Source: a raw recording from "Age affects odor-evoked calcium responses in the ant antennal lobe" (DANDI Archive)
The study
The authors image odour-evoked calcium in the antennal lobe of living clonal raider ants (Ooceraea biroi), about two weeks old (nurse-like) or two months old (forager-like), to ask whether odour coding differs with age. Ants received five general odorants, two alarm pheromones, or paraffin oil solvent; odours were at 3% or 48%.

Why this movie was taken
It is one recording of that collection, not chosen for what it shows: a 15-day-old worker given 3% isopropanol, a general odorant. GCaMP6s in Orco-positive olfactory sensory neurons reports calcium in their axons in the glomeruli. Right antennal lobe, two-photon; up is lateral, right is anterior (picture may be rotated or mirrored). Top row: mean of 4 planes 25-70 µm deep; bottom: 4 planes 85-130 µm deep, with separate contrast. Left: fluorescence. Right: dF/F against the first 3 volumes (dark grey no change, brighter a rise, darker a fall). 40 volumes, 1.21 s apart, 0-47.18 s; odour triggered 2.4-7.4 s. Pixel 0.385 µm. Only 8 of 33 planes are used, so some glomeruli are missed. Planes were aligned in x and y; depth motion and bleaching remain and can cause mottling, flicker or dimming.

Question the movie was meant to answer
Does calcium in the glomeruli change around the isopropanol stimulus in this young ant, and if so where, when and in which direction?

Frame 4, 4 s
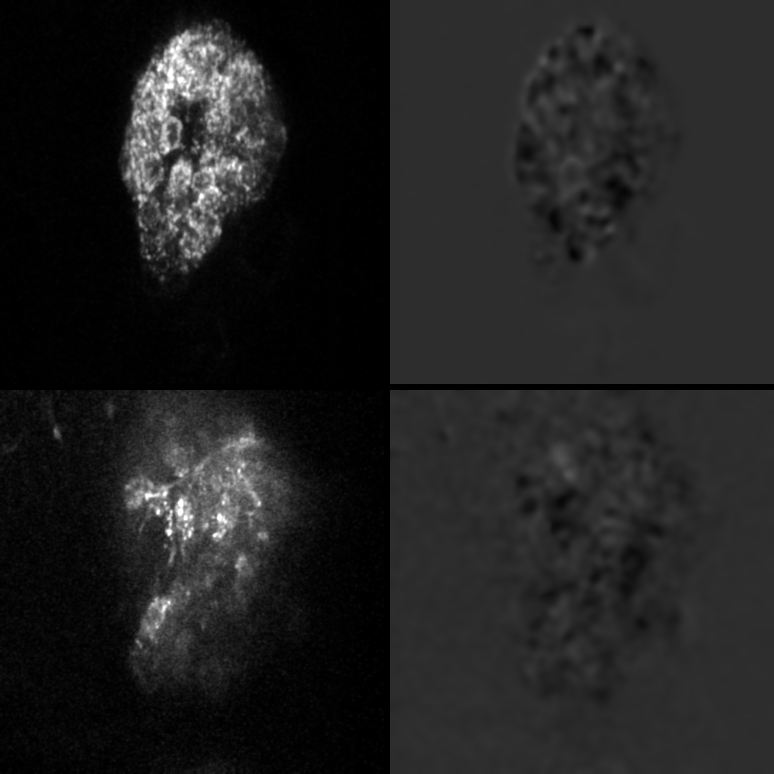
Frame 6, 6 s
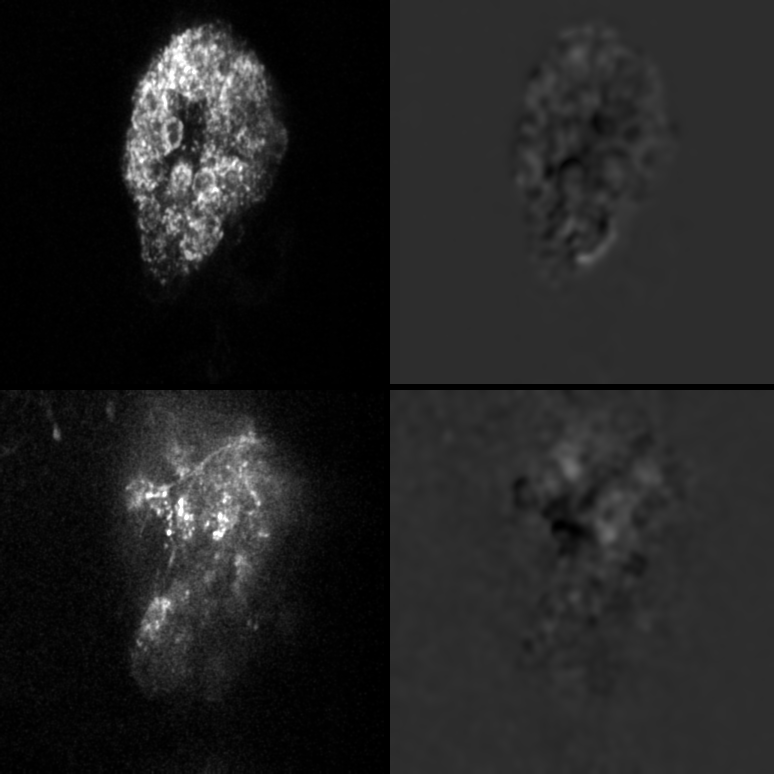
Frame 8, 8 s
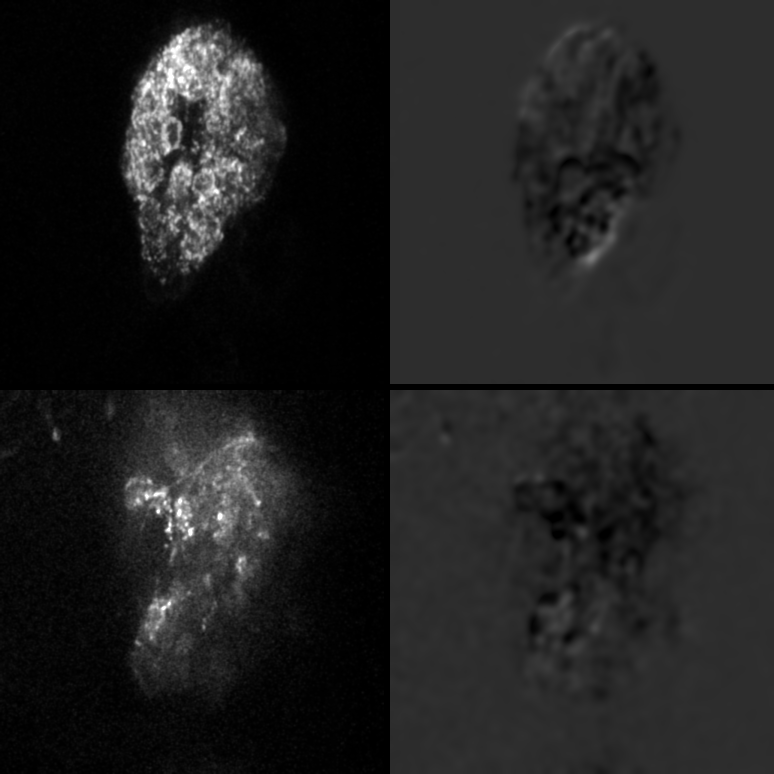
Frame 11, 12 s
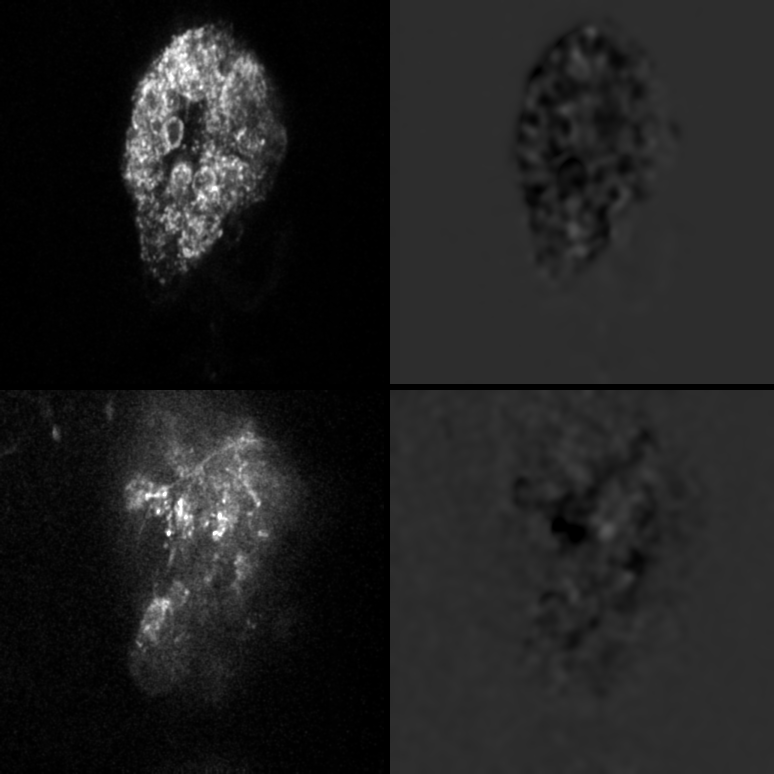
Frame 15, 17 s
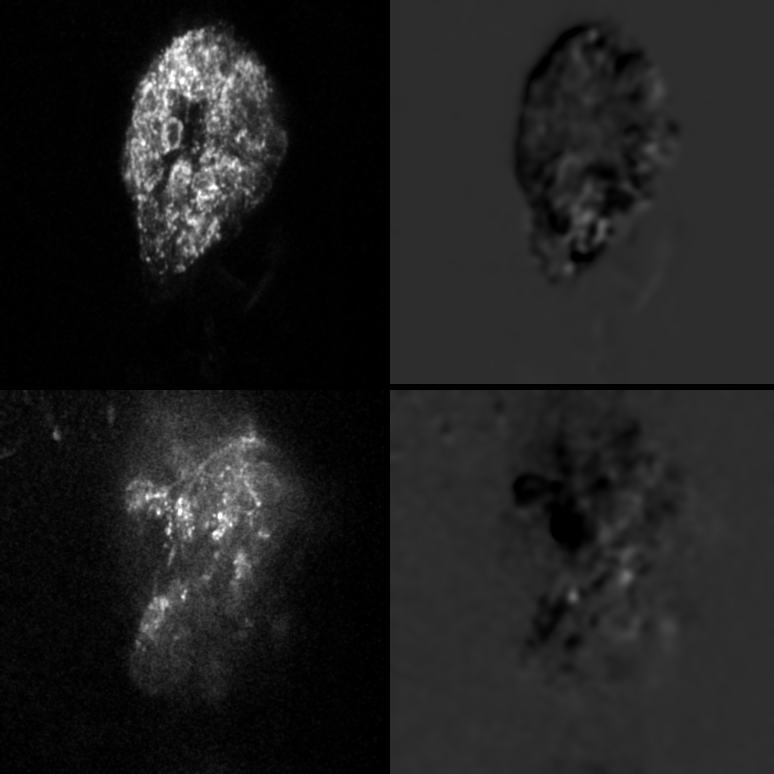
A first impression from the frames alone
Posterior clusters lose about half their fluorescence and do not recover through several lobe positions. Seen: a rounded area darkens from about 2.4 s, is about a third down by 17 s and about 50% down by 41-47 s. It stays dark whether the lobe is near baseline (30-36 s) or displaced (13-18 s, 41-45 s). The adjacent anterior spots return to similar brightness in similar positions. Inference: reversible movement alone does not explain this. Possible causes are decay of calcium raised before the recording, a slow receptor-channel-specific fall in OSN input, lasting presynaptic inhibition, or stronger bleaching of a calcium-loaded, bright compartment. The fall starts in the volume containing the trigger, which is too early to credit to odour. It was far weaker in this ant's other isopropanol trial, which argues against a fixed bleaching rate.

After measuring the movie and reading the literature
One ant axon strip slowly loses its glow
In one of three recordings from one young ant, a strip of smell-nerve endings about 5 by 13 micrometres lost roughly half its calcium-sensor glow over 47 seconds and did not recover when the brain moved back; whether calcium fell or the strip slowly slid out of view is untested.

A strip of sensory axon puncta at the deep posterior side of this ant's antennal lobe dims more than its surroundings, but its cause cannot be decided from the supplied planes. Each half of the picture averages four planes 15 µm apart, so slow local slippage in depth could by itself produce a focal, lasting loss. The deciding tests, 3D registration and a calcium-insensitive marker, cannot be run here.

The strip falls to 0.46 of its start over 47 s; the lobe ends at 0.80-0.87. Among 62 bright puncta, 6 of the 10 in or beside the fading area end below 0.45 and none of the 52 others do, although 8 of those 52 end below 0.6. The first reader's 'whole cluster, dark in every position' is too wide. In the lower-right part 4 of 6 puncta brighten again while the lobe is displaced, and the bright upper-left puncta are clipped. Only the strip supports a non-reversing loss.

For the strip, reversible whole-lobe movement is insufficient. Volumes with equally similar top planes (0.99) still differ by about half, and anterior spots drop and return. About 60% of the loss is complete before the large displacement at 19-22 s. Against this, its residuals follow displacement (r 0.81), it steps down then and stays down, and its local pattern drifts while neighbouring patterns hold. Ordinary bleaching fits poorly: starting brightness does not predict loss in other puncta (r -0.01), and a punctum 2 µm from the strip keeps 0.73. An odour-locked onset is not favoured.

The same ant's two other recordings show no such run-down (0 of 2). Relative to the lobe, the strip starts higher here (2.1 against 1.5 and about 1.0). In raw units this excess vanishes with a 3 px change of alignment (454 against 464), so the evidence for a raised starting state is weak. In a patch scan this strip is the steepest of 342 patches in its movie, but other movies have extremes up to -0.69 against -0.67 here, with more motion scatter.

I put decay of raised calcium at about 40%, local slippage at 40%, bleaching at 15% and odour-driven suppression at 5%; all mechanisms are inferred. The source paper does not describe this. The nearest work opened is long spontaneous calcium events in pupal neurons of this species (abstract). What is left as new is one unrepeated event in one ant. Its practical use is a caution: with frames 1-5 as baseline, such a decay would look like a negative odour response.

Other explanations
(a) Slow, non-reversing local drift in depth or deformation (about 40%), nearly level with the leading reading. For: 4 averaged planes 15 µm apart miss the planes between; residuals track displacement (r 0.81); step at 19-22 s without recovery; 4 of 6 lower-right puncta return on displacement; local pattern changes; strip brightness is alignment-sensitive between trials. Against: neighbours a few µm away and the anterior spots return; about 60% of the loss comes earlier; matched volumes still differ by half.
(b) Bleaching, including faster bleaching of calcium-loaded sensor (about 15%). For: lobe loss of 13-20%; decay shape; the brightest 3% of pixels lose slightly more (-0.27 against -0.17 to -0.21, though they may include the strip). Against: starting brightness does not predict loss among unclipped other puncta (r -0.01); no extra loss in rec_16039015. Calcium-dependent bleaching is not excluded.
(c) Odour-driven suppression or presynaptic inhibition (about 5%). For: most of the fall follows the trigger. Against: onset not odour-locked, no recovery 40 s later, absent in the other 3% isopropanol trial.
(d) Display clipping or reversible whole-lobe movement alone: rejected for the strip, not for the lower-right group.

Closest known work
Nearest opened: PMC13733831 (abstract only): spontaneous, partly long GCaMP6s events in OSNs of the same ant species; differs in pupae, cell level, development.
PMC11265976 (opened): same data; odour responses and a tiny propionic-acid dip, no resting decay.
PMC3226658 (opened, passages): 5-s odours trigger a delayed store-dependent calcium component in fly OSN terminals; differs in species, reporter and seen stimulus.
PMC6581506 (opened, passages): slow adaptation in fly ORN/PN over seconds to tens of seconds; odour-driven, ORN calcium sustained.
PMC8270923 (opened, passages): Xenopus, presynaptic calcium usually homogeneous within a glomerulus, made uneven by stimulus trains; corrects drift, deformation and bleaching.
Left as new: a slow loss confined to part of one adult ant cluster, in 1 of 3 recordings, mechanism open.
PMC10334690 (guessed id for the earlier GCaMP6s ant paper): not in the open collection.

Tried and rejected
Per-pixel regression on time plus three top-plane motion components kept the hot spot, but those components correlate with time, so it is supportive only. Brightness-dependent bleaching: no correlation among unclipped other puncta. Odour-onset fits not favoured. Focal-loss scan in other movies: many hits where position match was poor, e.g. 288 px in rec_16038487 and 420 px in rec_16041919, against 369 px here and at most 13 px in well-matched rec_16039015. Raw starting-brightness excess: failed under a 3 px alignment change. The undilated sum in a check is invalid (zero iterations filled the image).

